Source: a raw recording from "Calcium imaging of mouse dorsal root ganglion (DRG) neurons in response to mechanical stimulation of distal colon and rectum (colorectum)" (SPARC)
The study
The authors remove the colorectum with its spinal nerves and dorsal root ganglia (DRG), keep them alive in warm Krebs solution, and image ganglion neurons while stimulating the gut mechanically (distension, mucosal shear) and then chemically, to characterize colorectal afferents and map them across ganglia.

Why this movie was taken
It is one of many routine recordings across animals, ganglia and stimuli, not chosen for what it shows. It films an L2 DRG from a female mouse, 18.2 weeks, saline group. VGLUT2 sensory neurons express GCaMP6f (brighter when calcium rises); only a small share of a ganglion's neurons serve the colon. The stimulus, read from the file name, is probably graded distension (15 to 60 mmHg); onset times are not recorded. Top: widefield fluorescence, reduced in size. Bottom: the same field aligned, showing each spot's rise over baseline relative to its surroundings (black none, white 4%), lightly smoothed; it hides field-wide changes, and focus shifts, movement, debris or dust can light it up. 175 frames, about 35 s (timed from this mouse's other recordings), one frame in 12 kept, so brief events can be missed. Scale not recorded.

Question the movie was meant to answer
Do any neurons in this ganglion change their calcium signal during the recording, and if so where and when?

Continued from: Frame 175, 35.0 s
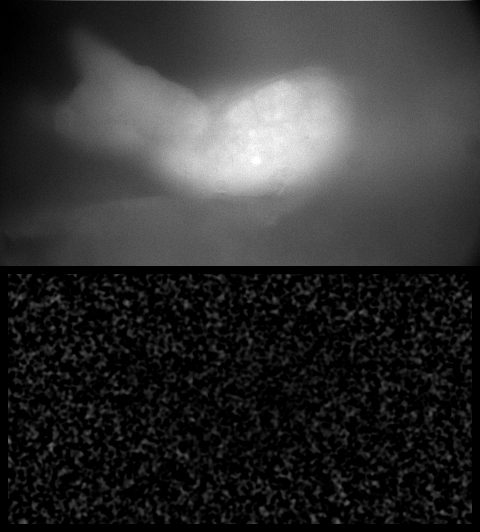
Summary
Gut stretch opens mechanically gated channels in afferent endings. Spikes travel along the axon and can invade the DRG soma, where voltage-gated channels admit calcium and GCaMP6f brightens. In this L2 ganglion, no soma in focus showed a convincing rise between 0.0 and 35.0 s. Two faint candidates at about 7.4 s were no more than grain or a single-sample flicker, and the brightest soma stayed flat.

The clear changes were mechanical. The ganglion was displaced from 18.1 to 22.7 s and, further, from 24.5 to about 29.4 s, by roughly a tenth of a soma's width at most. Crescents near the junction during these shifts are dust on the optics. Another distension recording of this ganglion shows two similar shifts slightly later, an L1 ganglion from another mouse shows rising steps, and the two shear recordings checked do not repeat the pattern. A similar preparation used five-second steps of 15, 30, 45 and 60 mmHg [PMC6513768]. The shifts are therefore probably the last two distension steps pulling on the nerves, though no pressure record confirms it. A patch beside the trunk's far tip came and went about once a second. The same rhythm at the same place appears in other distension and shear recordings of this ganglion, so it is moving material or tissue, not a response.

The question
No neuron detectably changed its calcium signal, so there is no responding cell to place or time. Local rises stayed under 0.7%, and the largest lay on dust rings. Brief test rises of 3%, about the least reported for one spike in a similar preparation, would have stood out, so even sparse firing in superficial somata is unlikely. Deep somata, a shared ganglion-wide rise or signals diluted by out-of-focus light could be missed. If the steps were distension, the superficial neurons of this ganglion ignored it. This does not show that L2 colonic afferents are insensitive, since there may be none in focus.

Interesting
1. One soma stayed much brighter than its neighbours and flat throughout. In one shear recording of the same ganglion, that soma alone among the bright ones stepped up by about 1% near 22 s and stayed raised. It may hold high calcium, express more indicator, or be damaged but still changing; one such event is weak evidence of a response. Repeated shear, then a depolarizing potassium pulse, would separate these.

2. The neurons were silent even during what were probably the strongest distensions. Tracing places colorectal afferents in T10 to L1 and L5 to S1 ganglia [PMC12401814], so L2 may hold few or none. Alternatively its afferents are high-threshold and deep, or the preparation responds poorly. I am fairly confident of the silence and unsure of its cause. Retrograde label from the colon, followed by potassium or capsaicin, would test both.

3. The ganglion itself probably reports the stimulus: its displacement came in five-second holds that grew with time. I am moderately confident that the gut was pulling through its nerves. Synchronized pressure and gut video, or slackening the nerve, would confirm it, and the shift could then serve as a timing mark where onsets were not recorded.

